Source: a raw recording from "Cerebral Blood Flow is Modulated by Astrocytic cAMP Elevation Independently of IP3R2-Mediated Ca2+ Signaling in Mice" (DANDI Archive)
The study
Astrocytes wrap the brain's blood vessels. The authors ask whether a rise in astrocyte cAMP changes vessel diameter, and whether that needs calcium release through IP3 receptor type 2 (IP3R2). bPAC, a bacterial enzyme that makes cAMP under blue light, was expressed in mouse cortical astrocytes by AAV.

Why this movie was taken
It is one of several similar recordings from IP3R2 knockout and wild-type mice given the same pulse, made for comparison; it was not chosen for what it shows. Awake female knockout, 14 weeks; somatosensory cortex from above, one-photon macroscope. Left: fluorescence of astrocytic Pink Flamindo, which brightens as cAMP rises; vessels are dark and single cells are not resolved. Right: smoothed brightness change from the first 18 s (mid-grey none, white brighter, black dimmer; -12% to +12%). Blue light is on from 18.9 to 19.9 s; the even flash then is light leaking into the camera. The clip is an excerpt (raw frames 231-830 of 1600), 4 frames averaged, 0.8 s per frame, 0 to 119.2 s. Motion and bleaching are uncorrected; blood volume, movement and bleaching also change brightness. Scale not recorded; view may be rotated or mirrored.

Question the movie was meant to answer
Without IP3R2, does astrocyte cAMP signal change after the blue-light pulse, and if so when, where and in which direction?

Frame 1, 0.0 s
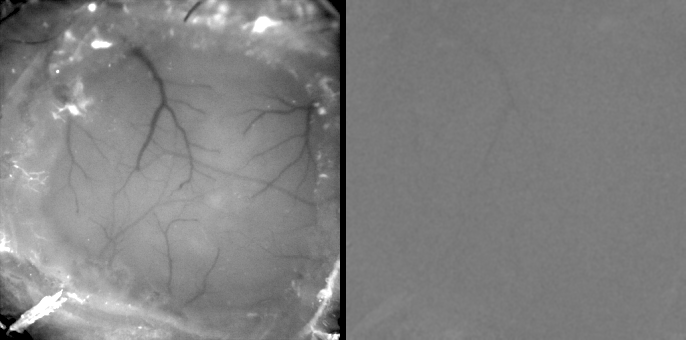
Astrocytes fill this cortex and press their endfeet against its blood vessels, so a signal inside them can reach the smooth muscle that sets vessel diameter. One such signal is cAMP, normally made by adenylyl cyclases (for example, downstream of noradrenaline receptors) and broken down by phosphodiesterases. Here bPAC will bypass the receptors and make cAMP directly when the blue pulse arrives. These astrocytes lack IP3R2, known from other work as their main route for releasing calcium from the endoplasmic reticulum. bPAC should not need that channel to make cAMP, so this recording tests whether the first step survives without it; calcium itself is not measured.

The tissue is now at rest, about 19 s before the pulse. Pink Flamindo glows diffusely across the cortex, the pooled signal of many astrocytes, while branching surface vessels stand out dark, probably because blood carries no sensor and haemoglobin absorbs light. The change map is almost flat, so astrocyte cAMP sits close to its baseline average, with no local hot spot. Only the large branching vessel leaves a faint dimmer trace, more likely a slight difference in blood volume or brain position than in cAMP. Resting cAMP concentration cannot be read from this brightness.

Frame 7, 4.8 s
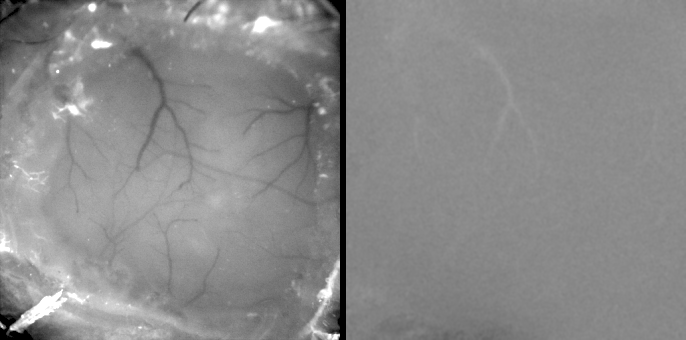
The cortex is not quiet even before the pulse: the awake animal probably moves or becomes briefly aroused, and its vessels shift in brightness with no light-driven bPAC activity yet. Between 1.6 and 2.4 s the branching surface vessels turn from faintly dim or neutral to brighter than baseline. They stand out most at 4.0 s and are fading by 4.8 s. Because the change follows the vessels, less haemoglobin in the light path (a small constriction or fall in blood volume) explains it better than astrocyte cAMP. The abrupt onset, together with changes at the window's edge, suggests that brain movement or a focus shift contributes.

The tissue between vessels brightens too, but not evenly. Central cortex gains about 1% at 2.4 s, falls back at 3.2 s and gains about 1% again at 4.8 s, while tissue and margin along one edge of the window gain about 2%. Arousal can release noradrenaline and raise astrocyte cAMP, but so fast a flicker suits blood or position better. In other work, cortex labelled only with GFP also brightens by about 1% when a mouse starts to run (PMC12119086). This is therefore not a cAMP response, but it does show how large spontaneous changes can be, which any response to the pulse must exceed.

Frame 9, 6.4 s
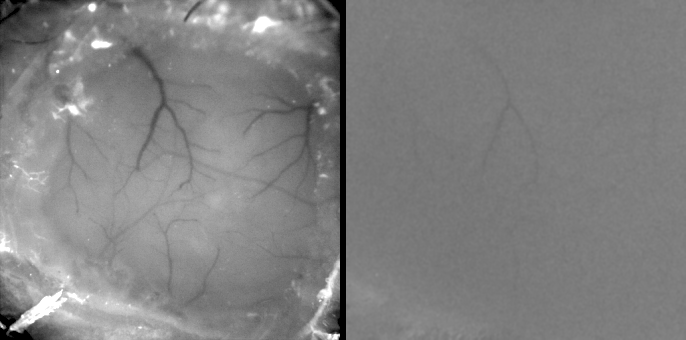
Blood volume has probably swung back the other way, still without any drive from bPAC. The large branching vessel goes from brighter than baseline at 4.8 s, through almost neutral with one daughter branch already faintly dim at 5.6 s, to dimmer along its trunk and both branches at 6.4 s. A smaller neighbouring vessel follows faintly. More haemoglobin in the light path, from slight dilation or refilling, would do this. Such a reversal within seconds could be spontaneous vasomotion or the blood-flow response that follows movement in awake mice. The window margin also changes sign, so a brain or focus shift probably still contributes.

The tissue between vessels loses its slight brightening and ends marginally below baseline. This fast, even reversal alongside the vessels weakens the idea that arousal had raised astrocyte cAMP, because phosphodiesterases would probably clear it more slowly. Pink Flamindo therefore gives no convincing evidence of a cAMP change before the pulse.

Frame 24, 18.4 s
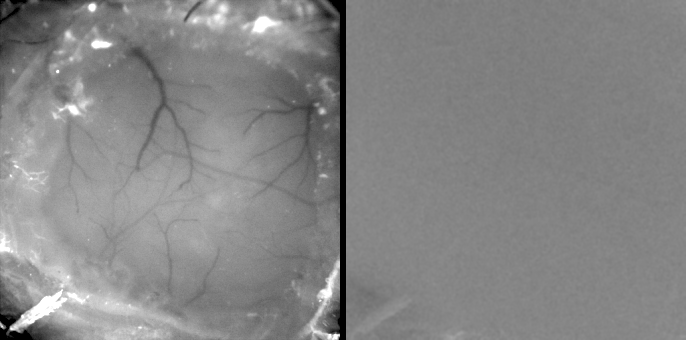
The cortex settles back to rest, and its astrocytes reach the eve of the pulse with no sustained change in the cAMP signal. The dimming of the large branching vessel has gone by 8.0 s, and the tissue between vessels returns to baseline with it, so the extra blood volume has probably cleared. Both then stay nearly level until about 15 s. The vessel and surrounding tissue next dim together, the tissue by about 1% at 17.6 s, and recover within a single frame at 18.4 s. Most of the window margin dims and recovers by a similar amount, so a shift of the brain or focus probably contributes alongside any rise in blood volume. A fall in astrocyte cAMP fits poorly, because it would not reach the margin or reverse so fast. Two dips about 10 s apart would suit slow vasomotion, but are too few to show a rhythm.

One bony corner of the margin keeps changing sign on its own, again probably because the brain still shifts slightly. Flatness is partly built in, since these seconds define the baseline, but the tissue shows no obvious steady drift from bleaching. The light flash is not yet visible, so the pulse has given bPAC no detectable drive.

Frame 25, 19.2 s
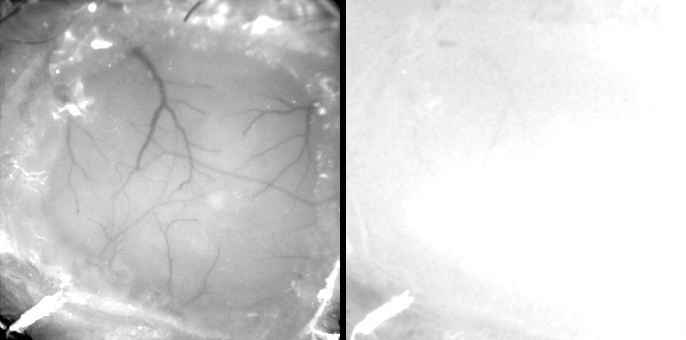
The astrocytes are now receiving the blue pulse, and bPAC is probably starting to make cAMP, but this frame cannot show it. The whole field brightens between 18.4 and 19.2 s, including the non-cortical window margin, and much of the change map saturates. A rise this abrupt, which ignores tissue boundaries, is blue light leaking into the camera, not Pink Flamindo reporting cAMP.

In other work, light activates bPAC's flavin-binding domain well within a second, and the cyclase then stays active for several seconds or more in the dark. It converts ATP to cAMP directly, so it should need neither receptors nor IP3R2.

The flash is weaker around the large branching vessel than across the opposite side of the cortex. This may mean that bPAC is driven unevenly, but reflection and baseline brightness also shape the pattern. Any brightness that remains once the light is off will be the first usable evidence of cAMP.

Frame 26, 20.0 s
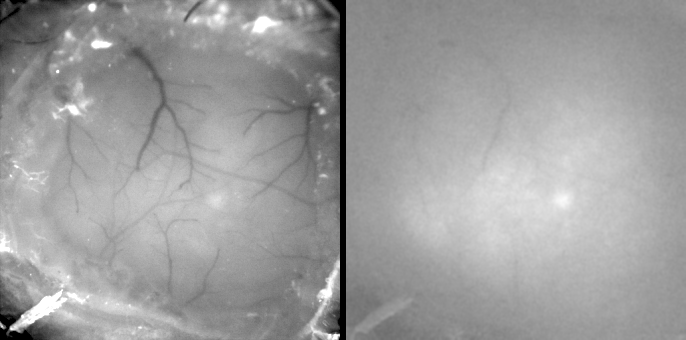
The astrocytes are probably beginning to accumulate cAMP made by bPAC, though this frame is only suggestive. The whole-field flash collapses between 19.2 and 20.0 s, but central cortex stays brighter than baseline, as a broad patch with one small hot spot. The residue is not simply a fainter flash: at 19.2 s the far side saturated right out to the window's edge, whereas now brightness concentrates over tissue and falls towards the margin. That suits Pink Flamindo in the cells.

Still, the margin also remains slightly bright, and this averaged frame may include the last of the pulse. Some leak, or a direct effect of blue light on the sensor's brightness, could therefore contribute. The patch and hot spot could mark stronger bPAC drive or expression. A daughter branch of the large vessel stands out only faintly dimmer than its surroundings; sensor-free blood would do that without dilation. If cAMP is rising, the signal should persist or grow, not vanish with the light.

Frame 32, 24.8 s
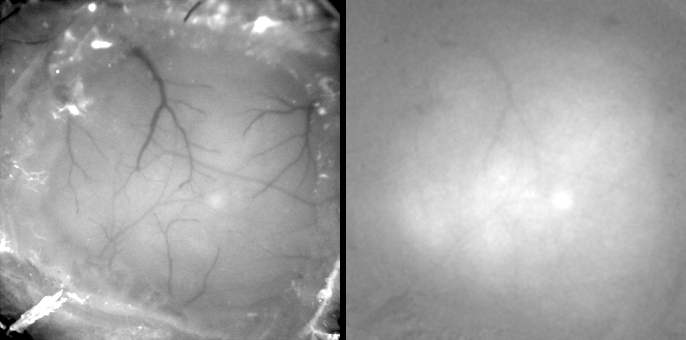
The astrocytes have now very probably raised their cAMP without IP3R2. Most of the gain comes early: with the light off, Pink Flamindo over central cortex already stands about 8% above baseline at 20.8 s, and it climbs only to about 10% by 24.8 s. Leaked light cannot last or grow in the dark, and in other cells blue light alone barely changes this sensor (PMC5544736). The later climb is only partly local, since tissue far from the patch brightens by about 1% too. Even so, the central excess over that outer cortex grows from about 5% to 6%. That suits bPAC that stays active after the pulse and makes cAMP faster than phosphodiesterases remove it, although a sensor that needs a few seconds to respond could give the same slow finish.

The broad patch strengthens in place, while the hot spot has reached its full contrast, about 3% above its immediate surroundings, by about 21 s and then simply rises with them. Neither moves, which suggests uneven bPAC drive or expression rather than a wave passing between astrocytes. The large vessel and a finer one crossing the cortex stand out as dimmer than tissue around 21.6 s, nearly vanish by 23.2 s, then return faintly. Blood volume or brain position is probably fluctuating, but with no sustained vessel brightening, blood loss explains the tissue's rise poorly.

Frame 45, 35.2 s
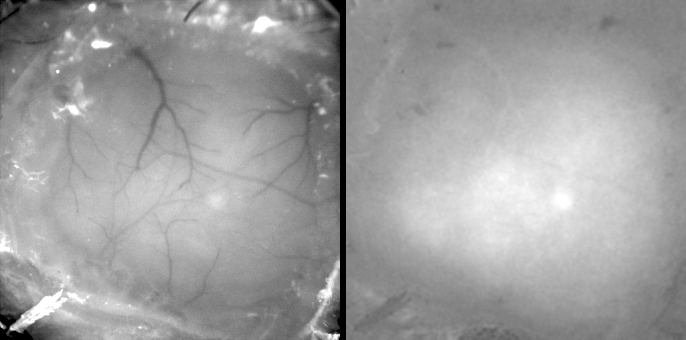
The astrocytes now hold their raised cAMP rather than building it up much further, still without IP3R2. Pink Flamindo stays bright across central cortex from 24.8 to 35.2 s, about 15 s after the light went off. Its excess over outer cortex remains between about 5.5 and 6%, so decline is not yet established. A plateau suggests that waning bPAC synthesis roughly balances phosphodiesterase breakdown. Slow sensor kinetics could also prolong it; full sensor saturation is possible but cannot be tested here.

The broad patch and hot spot keep their places and show no travelling edge, which further supports local production over spread between astrocytes.

Blood volume or brain position swings on top of this plateau. The large vessel brightens slightly around 32.8 s, as part of the margin changes. At 34.4 s it and finer vessels stand out dark, while patch, outer cortex and much of the margin all drop by about 1 to 2%, and at 35.2 s it is a faint bright outline. Movement probably contributes, so this is not evidence of constriction. The patch's excess persists through these changes, which makes blood volume an unlikely main cause.

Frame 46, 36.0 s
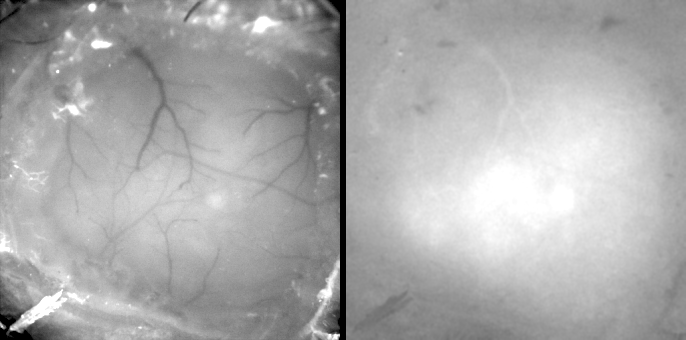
The whole field brightens in one step on top of an astrocyte cAMP signal that was already raised, probably because the brain or focus shifts while the cortex also holds less blood. The large branching vessel, a faint bright outline at 35.2 s, now stands out along its trunk and daughter branches. Within 0.8 s vessel, central patch and outer cortex each gain about 2%, taking the patch past the map's upper limit. The window margin gains a similar amount, however, and less haemoglobin in cortex cannot explain that part. The vessel's own change relative to tissue came mostly one frame earlier, which does suit a small loss of blood or a slight displacement. The pairing resembles the event before the pulse at about 2 s, when bPAC had no light to drive it.

A new burst of cAMP explains this poorly: the central patch gains no more than the cortex around it, the hot spot keeps the same excess over its neighbours, and sensor-free blood should not brighten with cAMP. Arousal could add cAMP through noradrenaline, but in other work brief noradrenergic activity left astrocyte cAMP unchanged and longer activity raised it over tens of seconds (PMC6981284). The vessel change might include constriction, but one brief episode cannot tie it to the astrocytes' cAMP.

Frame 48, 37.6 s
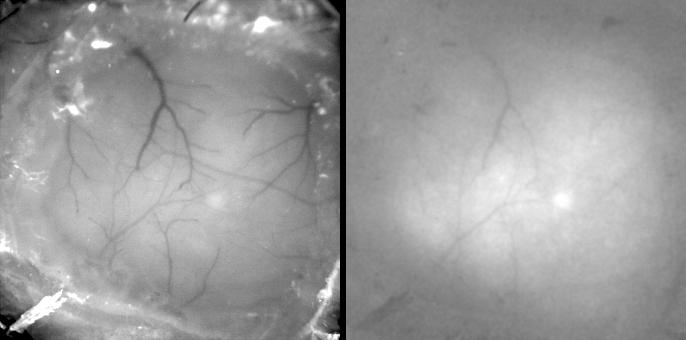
The cortex has probably refilled with blood within about 1.6 s, while its astrocytes keep their raised cAMP. The large branching vessel goes from brighter than its surroundings at 36.0 s, through nearly invisible at 36.8 s, to dimmer along its trunk and both daughters at 37.6 s, when finer vessels across central cortex also stand out dark. The vessel loses nearly 4%, clearly more than the tissue's roughly 2.3%, as returning haemoglobin would predict. The window margin loses 1 to 2% as well, so a shift of the brain or focus accounts for much of the shared drop. The same sequence, somewhat slower, occurred before the pulse, so it needs no bPAC drive; vasomotion or the blood-flow response to arousal or movement could produce it. Dilation is possible, but vessel width is not measured, and sensor-free blood looks dimmer anyway beside brightened tissue.

This rapid reversal weakens the idea of a new cAMP burst at 36.0 s. Pink Flamindo remains about 9% above baseline in the central patch. The hot spot looks sharper only because the map no longer saturates around it; its true excess over its neighbours, about 3%, is unchanged, and it stays put. That fits stronger local bPAC drive or expression, and cAMP production that outlasts a swing in blood volume.

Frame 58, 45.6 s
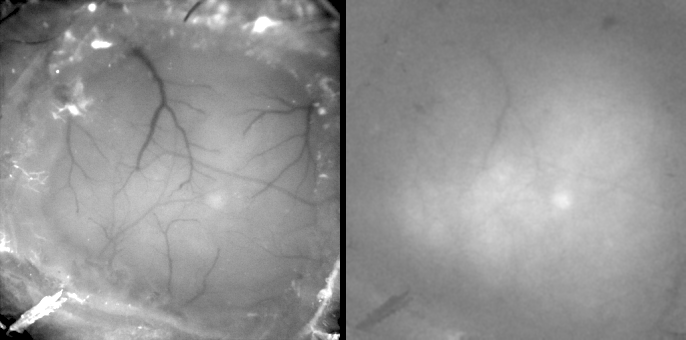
The astrocytes may begin to lose cAMP slowly, but most of this dimming cannot yet be credited to phosphodiesterase breakdown. Pink Flamindo over the central patch falls gradually from about 9% to 7% above baseline between 37.6 and 45.6 s. Outer cortex falls almost as much, from about 3.6% to 2%, and most of the margin loses about 1%. The patch's excess over outer cortex therefore slips only from about 5.3% to 5.1%, and the hot spot keeps its full contrast about 26 s after the light. If each region were clearing its own cAMP in proportion, the brightest areas should lose most. Bleaching, returning blood volume or brain shift probably accounts for much of the shared fall, although even clearance across the cortex could add to it. Where bPAC drive was strongest, synthesis may still nearly match breakdown.

The vessels do not follow this slow trend. The large one's dim trace nearly vanishes at 40.0 s, returns faintly, is almost lost again at 44.0 s, then reappears at 45.6 s; the finer central vessels that stood out at 37.6 s largely fade. These fluctuations suit blood volume or movement, and show no sustained vessel response to the astrocytes' cAMP.

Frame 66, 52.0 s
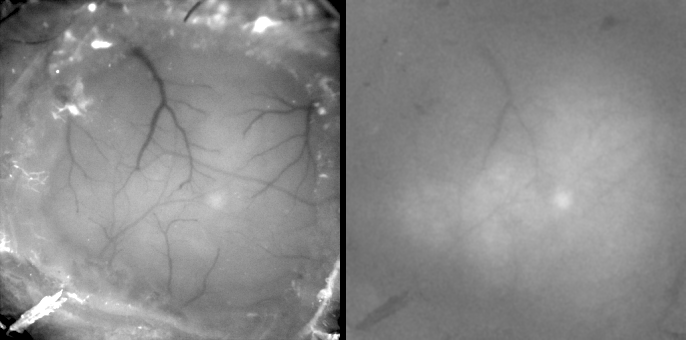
The astrocytes now probably clear cAMP faster than bPAC replaces it, beneath another swing in blood volume and brain position. The central patch loses its lead: its excess over outer cortex falls from about 5% at 45.6 s to 4% at 52.0 s. Part of that loss comes before 49.6 s, while outer cortex is level or slightly brighter, so field-wide dimming cannot explain it and local phosphodiesterase breakdown can. The hot spot, by contrast, keeps its full 3% excess over its neighbours about 32 s after the light, perhaps because more bPAC there sustains synthesis, or because its sensor lies nearer saturation.

The vessels go their own way. The large branching vessel's faint dim trace is lost by 48.0 s and turns brighter than its surroundings at 48.8 to 49.6 s. It is dim again by 51.2 s, and by 52.0 s both daughters and finer vessels crossing central cortex stand out dark. Tissue brightness drops with them after about 50 s, so returning haemoglobin, with some brain shift, probably explains much of this late dimming rather than a sudden loss of cAMP. The same sequence before the pulse needed no bPAC drive, so it is not evidence that astrocytes are now controlling the vessels.

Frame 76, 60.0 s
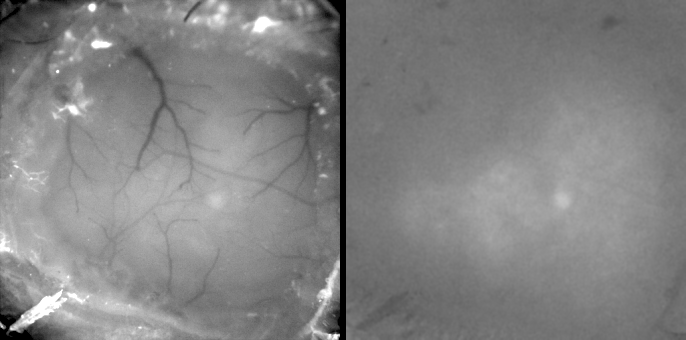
The astrocytes are now probably clearing cAMP more clearly than they replace it, with phosphodiesterases outpacing what remains of bPAC synthesis. Pink Flamindo fades steadily across the central patch from about 53.6 to 60.0 s, and the hot spot dims too, though both still stand above the surrounding tissue about 40 s after the light.

This decline is better separated from blood volume than the drop before 52.0 s. The dark traces of the large and finer vessels vanish by 53.6 s; only the large one returns faintly at 56.0 to 57.6 s and is almost gone at 60.0 s, while tissue keeps dimming. A diffuse rise in capillary blood could still contribute. Tissue near the large vessel and the window margin also slip slightly below baseline, so bleaching or a brain shift probably exaggerates the fall. However, the patch loses contrast against its surroundings, which uniform dimming alone would not explain.

The patch shrinks in contrast without moving, as local clearance would predict.

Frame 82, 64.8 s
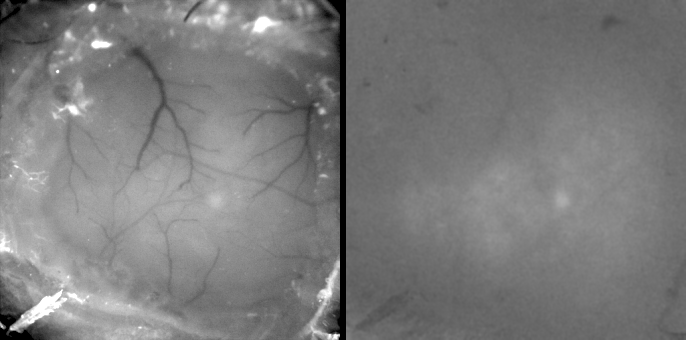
The astrocytes probably continue to clear cAMP, and about half of the dimming here can be credited to them. Pink Flamindo over the central patch falls by nearly 2% between 60.0 and 64.8 s, from about 3% to 1% above baseline. Outer cortex and margin fall too, by about 1%, and the patch's excess over outer cortex shrinks from about 3.3% to 2.4%. The shared part suits bleaching, a diffuse rise in blood volume or a brain shift, since cleared cAMP alone should bring the sensor back towards its resting level rather than below it; the lost contrast suits local breakdown.

The patch and hot spot still exceed their surroundings about 45 s after the light, and neither moves or spreads. The hot spot remains the most distinct, perhaps because more bPAC there left more cAMP to break down.

The large vessel turns faintly dim at 61.6 to 62.4 s, fades at 63.2 s, and is as dim again at 64.8 s, when the whole field also drops by about 1%. This is ordinary fluctuation, with no sustained vessel response.

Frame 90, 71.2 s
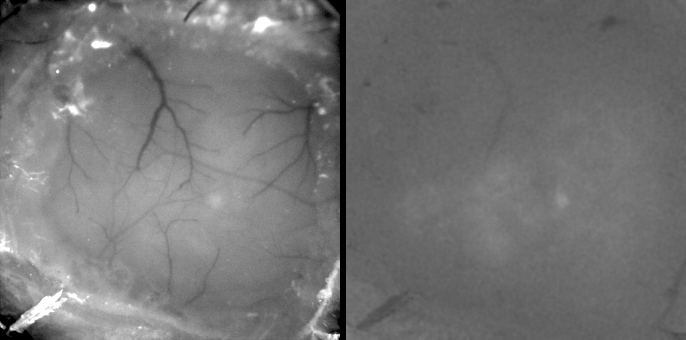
The astrocytes probably still hold some of the cAMP made by bPAC, although most of the excess may now have been broken down. Between 64.8 and 71.2 s Pink Flamindo weakens slightly further, leaving much of the central patch close to its pre-pulse brightness. That does not prove cAMP has returned to rest: the outer cortex has sunk further below baseline, so bleaching, diffuse blood volume or a brain shift is probably pulling the whole field down. The patch remains brighter than that surrounding tissue about 51 s after the light, and the hot spot is still distinct and in place, as expected if clearance is local and unfinished.

Blood volume or brain position keeps fluctuating on top. One daughter of the large vessel darkens by 68.0 s, is almost lost by 70.4 s and returns at 71.2 s, when tissue dims slightly too. Part of that last drop is therefore probably not cAMP loss.

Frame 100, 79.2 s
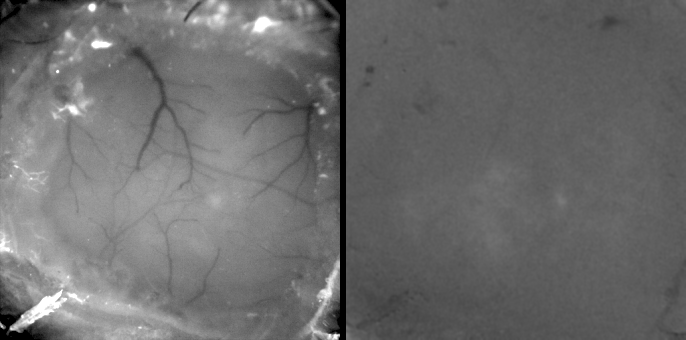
The astrocytes probably keep clearing the last of the bPAC-made cAMP, beneath another brief loss of blood volume. The large branching vessel turns from faintly dim at 71.2 s to brighter than its surroundings at 72.8 to 73.6 s. A second branching vessel near the window's edge joins it; both linger more faintly to about 76.0 s and are lost at 76.8 s. Such episodes also occurred before the pulse and have come at uneven intervals, which suits spontaneous vasomotion, arousal or brain movement better than control by steadily falling cAMP.

As the vessels fade at 76.8 s, central patch, outer cortex and window margin all drop abruptly by about 1.2 to 1.7%. Cyclic AMP cannot be cleared across margin and cortex in one frame, so returning blood and a shift of the brain or focus explain that step better. Beneath it, the patch's excess over outer cortex falls from about 1.7% at 71.2 s to 1% at 79.2 s, and the hot spot's excess falls alongside. Local cAMP breakdown would do that. The hot spot, faint but in place about 59 s after the light, suggests clearance is nearly but not fully complete.

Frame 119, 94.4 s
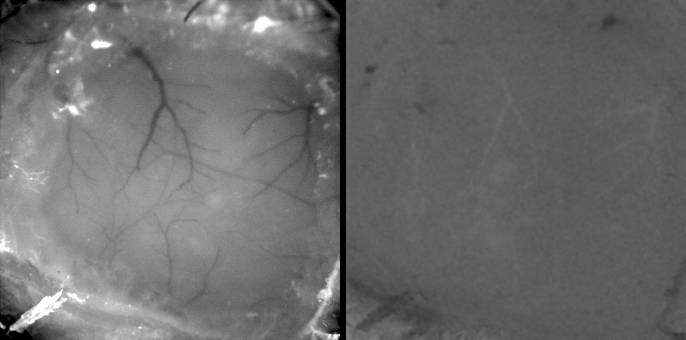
The astrocytes have now probably cleared nearly all the cAMP made by bPAC. Between 79.2 and 94.4 s the central patch and hot spot keep losing contrast against surrounding cortex. The hot spot is weak by 86.4 s, barely traceable at 92.0 s and lost in the background by 94.4 s, about 75 s after the light, while a trace of the patch remains. Contrast fades in place while outer tissue ends where it began, so local phosphodiesterase breakdown explains it better than a field-wide effect. The sub-baseline level that remains, about 3%, is probably bleaching, diffuse blood volume or brain shift, and it prevents an absolute reading of resting cAMP.

The vessels flicker several times as this happens. The large vessel, its daughters and the branching vessel near the window's edge become brighter than tissue around 82.4 s, at 88.0 s and at 90.4 to 91.2 s. The large vessel is faintly dark at 92.8 s, and the group is bright again by 94.4 s. Tissue and margin rise and fall with them by up to about 1%. Repeated changes in blood volume or brain position would do this; with the astrocyte signal nearly gone and no matching change in it, a cAMP-driven constriction is a poor explanation.

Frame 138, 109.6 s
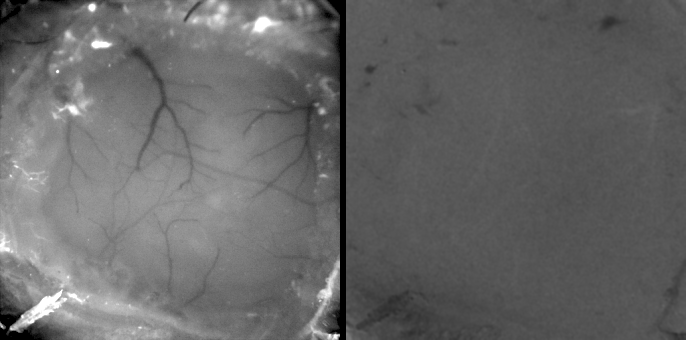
The astrocytes have probably returned close to their pre-pulse cAMP level, with no second rise. The last faint lighter areas in central cortex, just discernible at 94.4 to 96.8 s, can no longer be told from background by 109.6 s, about 90 s after the light. Tissue is now almost even, so little regional excess remains for phosphodiesterases to clear. It sits nearly 4% below its starting brightness, and the window margin lies about as low, which suits bleaching, diffuse blood volume or brain shift better than cAMP below rest. Bleaching alone fits awkwardly, because the fall has nearly levelled off since about 93 s. A small, evenly spread remainder of cAMP could be hidden beneath that offset.

The vessels keep flickering. The large vessel is bright at 95.2 s, almost lost at 96.8 s, and brightens again around 97.6, 104.0 and 108.0 s before becoming barely traceable at 109.6 s. The branching vessel near the window's edge stays slightly brighter than tissue throughout. Fluctuating blood volume or position could explain the flicker, and bleaching of sensor-filled tissue around sensor-free blood the lasting edge-vessel contrast; neither requires constriction.

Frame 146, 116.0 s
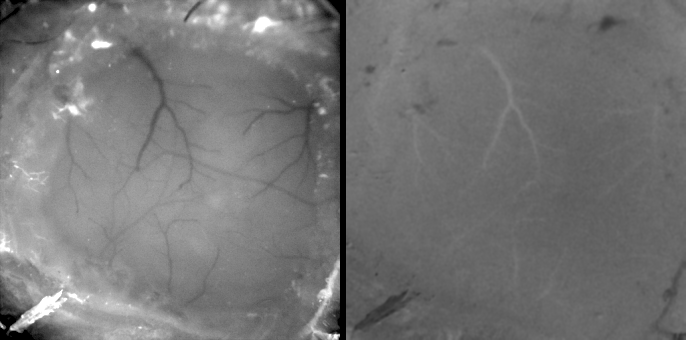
The cortex probably loses blood volume again, with a brain shift on top, while its astrocytes show no renewed cAMP response. The large branching vessel brightens faintly at 110.4 s, disappears by 112.0 s, then brightens progressively from 112.8 to 116.0 s along its trunk and both daughters. Branching vessels on either side and finer ones across the cortex join in. Less haemoglobin in the light path would do this, as in the episode before the pulse.

Tissue lightens with them, steadily from 112.8 s and with the largest single step between 115.2 and 116.0 s, gaining about 1.5% but staying about 2% below its starting level. Bleaching cannot reverse like this, so part of the earlier dimming was probably blood or position. The gain is greatest toward the window's edge and includes the margin, while central cortex, where Pink Flamindo rose after the pulse, is now among the darker areas. A second burst from bPAC should have favoured that patch, so movement or lower blood volume is likelier. Stronger bleaching where the sensor is brightest could explain the darker centre. Some constriction is possible, but about 96 s after the light, cAMP is an unlikely trigger.

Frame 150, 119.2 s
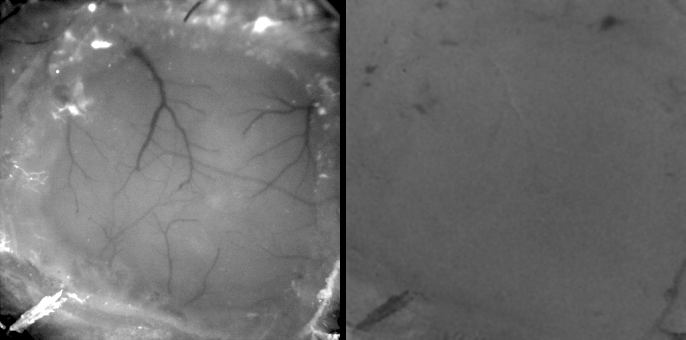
The cortex probably regains the blood it had briefly lost, while its astrocytes show no second cAMP rise. The large branching vessel stays brighter than tissue through 116.8 s, weakens by 117.6 s and leaves only a thin line along the trunk and one daughter at 119.2 s. The branching vessels on either side fade too, and tissue darkens evenly, mostly in the last frame. A patch of window margin brightens abruptly at 116.8 s and then fades, so brain movement probably contributes; the thin line may be a slightly displaced vessel edge.

Central cortex ends nearly uniform and about 3% below its starting brightness, an offset about a third as large as the response itself, probably from bleaching, blood volume or position rather than cAMP below rest. Without IP3R2, these astrocytes therefore very probably raised cAMP within seconds of the pulse, most strongly in central cortex, held it for roughly 15 s and cleared most of it by about 75 s after the light. One knockout recording cannot show whether wild-type astrocytes respond differently.

